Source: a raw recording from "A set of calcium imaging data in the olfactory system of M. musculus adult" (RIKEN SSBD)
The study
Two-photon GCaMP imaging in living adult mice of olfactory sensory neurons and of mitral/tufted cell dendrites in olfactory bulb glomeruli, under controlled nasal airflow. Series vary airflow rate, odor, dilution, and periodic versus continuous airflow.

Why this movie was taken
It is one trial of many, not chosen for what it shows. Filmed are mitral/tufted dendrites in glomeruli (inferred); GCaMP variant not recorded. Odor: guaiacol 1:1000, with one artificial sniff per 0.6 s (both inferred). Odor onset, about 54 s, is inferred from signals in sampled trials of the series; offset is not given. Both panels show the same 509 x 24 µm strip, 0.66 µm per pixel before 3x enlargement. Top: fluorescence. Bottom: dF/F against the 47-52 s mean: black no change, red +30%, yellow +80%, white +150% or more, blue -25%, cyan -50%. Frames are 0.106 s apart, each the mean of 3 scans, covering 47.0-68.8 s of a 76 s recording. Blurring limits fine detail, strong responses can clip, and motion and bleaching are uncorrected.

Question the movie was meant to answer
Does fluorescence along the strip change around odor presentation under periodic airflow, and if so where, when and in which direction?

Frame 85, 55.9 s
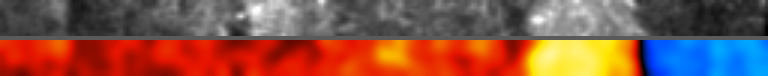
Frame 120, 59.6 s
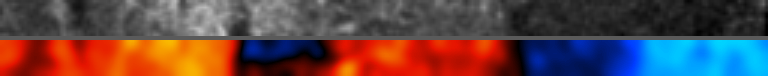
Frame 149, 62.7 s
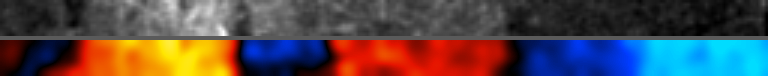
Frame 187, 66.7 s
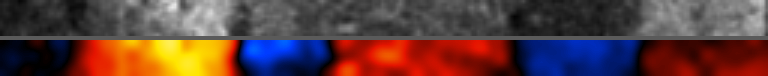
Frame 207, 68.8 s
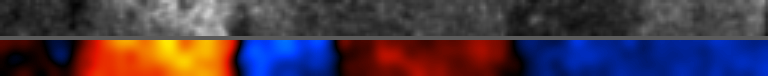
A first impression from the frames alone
Odor pushes units toward opposite sniff phases, and one shift persists after the end glomerulus recovers. Seen: at 59.4 s the tissue beside the middle glomerulus is high and the strip's other end is low; 0.2 s later (59.6 s) this reverses. Late in the movie the same tissue is highest near 65.9 and 66.5 s, when the end glomerulus is emptiest, about 0.3 s after its peak instead of about 0.1 s before odor. Inference: odor-evoked input arrives later than airflow input in this unit, or early-sniff inhibition delays it. Persistence suggests odor-driven input continues while airflow responses return nearby.

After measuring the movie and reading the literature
Odor moves the sniff timing of glomeruli
In one trial, after an odor a patch of smell-circuit dendrites brightened about 0.2 s later in the 0.6-s artificial sniff in all 19 sniffs measured, and stayed late after a silenced glomerulus nearby pulsed again; most likely a new odor-driven rhythm took over from a weak background one.

Said first: this is one trial, without replicate, airflow trace or odor offset, so timing can be measured but its cause cannot.

Before odor, each artificial sniff of clean air lights the end glomerulus first and the middle glomerulus about 0.07 s later; a faint rhythm fills the rest of the strip about 0.1 s after the end glomerulus. When odor arrives near 54.6 s this order breaks up. The tissue between the middle glomerulus and the early responder brightens and pulses 0.2 s later in the 0.6-s sniff: 19 of 19 sniffs after odor, 0 of 11 before. The strip's other end pulses earlier in 7 of 7 odor sniffs, by less than one frame. The two become nearly opposite, which is what the reader saw at 59.4 and 59.6 s.

The end glomerulus falls silent and then regains its rhythm about 0.04 s early. The in-between tissue does not go back: its lag behind the end glomerulus is 0.34 s against 0.10 s. Nor is it alone. Three of six sites stay late, the middle glomerulus and the sustained responder among them; three do not.

This is not sluggish calcium. Trough, half-rise and peak all move by about 0.2 s, decay is no longer, and simple slowing could add 0.15 s at most. Lateral motion is too small, the three-scan average is symmetric, and no pixel in this tissue is clipped. Axial motion is untested.

What moved needs care. Before odor the rhythm here is weak, nearly uniform and in step with unrelated regions and dark gaps, as diffuse signal would be. After odor it sits on bright dendritic structures in a pattern constant to the end. The two patterns do not match (r = -0.04; 0.99 expected from noise alone). So odor most likely recruits late-phase dendrites whose rhythm overrides a background one. Against this, dim parts of the tissue are late too, and the earlier rhythm loosely followed brightness. The middle glomerulus, strongly airflow-driven, slid later by about 0.24 s over several sniffs, but its pattern also changed (r = 0.53), so a pure delay is not shown there either.

Later input and early-sniff inhibition cannot be separated. Persistence cannot be assigned: residual odor is ordinary, and another artificial-sniff study reports incomplete clearance.

The nearest paper opened reports odor-evoked timing shifts in mitral cells, as an advance. The probable source paper, unopened, has phase coding in its title and from memory reports such shifts. What is left is a delay that outlasts a neighbour's recovery, seen once, and a caution against reading background rhythms as a cell's own phase.

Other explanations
1. True delay of the same dendrites in D (about 23%). For: onset shift; C beside it is late too; dim parts of D are late. Against: pre-odor pattern r = -0.04 with the late pattern, 0.99 expected.
2. Slower calcium decay or saturation alone (about 2%). Against: half-decay unchanged or shorter, onset moves 0.20 s, first-order limit 0.15 s.
3. Motion or focus (about 4%). For: axial motion cannot be tested; before odor there was apparent sniff-locked lateral movement of 0.21 display px (about 0.05 um; 0.06 or less after odor), which may be brightness change. Against: too small, and regions in the same frames hold different phases.
4. Averaging, excerpting or period drift (about 1%). The 3-scan mean is symmetric and attenuates the fundamental only to 0.95; regions are compared in the same frames; D has no clipped pixels.
5. Spillover of C's late rhythm into D (about 5%). For: nearly in phase, r = 0.88 late. Against: D has its own peaks on bright structures, larger than tissue nearer C.
6. For persistence: residual odor versus a lasting circuit state. Not separable.

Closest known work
Nearest opened: PMC7378796, mouse. Odor shifts sniff timing of putative mitral but not tufted cells. Same: odor-evoked phase shift from a baseline sniff rhythm. Differs: an advance of about 60 ms in excited cells under anesthesia, by electrophysiology; here a delay of about 200 ms in dendritic calcium. Left as new against it: the sign and size of the shift, and persistence while an airflow-driven neighbour recovers, in one trial. It cites Fukunaga 2012 and Igarashi 2012 for phase advance, and Iwata 2017 for sniff-locked imaging.
PMC6597857 (passages opened): artificial inhalation and two-photon imaging; mitral/tufted onset latencies are later and broader than in OSNs; suggests feedforward inhibition may underlie longer latencies; notes small transients after odor from incomplete clearance. Differs: 0.25 Hz inhalation, clean-air responses rare, no within-trial airflow-to-odor shift in the passages read.
PMC12236928 (passages opened): latencies within a sniff, awake mice; no airflow rhythm shift in passages read.
PMC3027679 (passages opened): flow-rate effects and air-sensitive mitral/tufted cells in rat; no odor phase shift in passages read.
PMC7335155 (passages opened): odor antagonism in OSNs; cites Iwata 2017.
PMC4672005 (passages opened): latency changes with concentration and adaptation.
PMC3610170 (searched within): no match for the terms.

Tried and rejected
Slow decay alone: rejected by onset times and the 0.15 s limit. Motion: in-plane sniff-locked movement too small; axial untested. Clipping: none in D, 0.4% or less of pixels elsewhere. Averaging: symmetric, little attenuation. Single-frame coincidence: rejected, 19/19 sniffs. 'One shift persists': too narrow, B, C and D all stay late. Clean shift of one set of neurites in D: against the pattern test. My own first claim that C is a clean same-tissue delay: weakened, its pattern changed too. First motion script failed on a library argument and was rerun. Unaveraged scans, recorded airflow and other trials were not available.

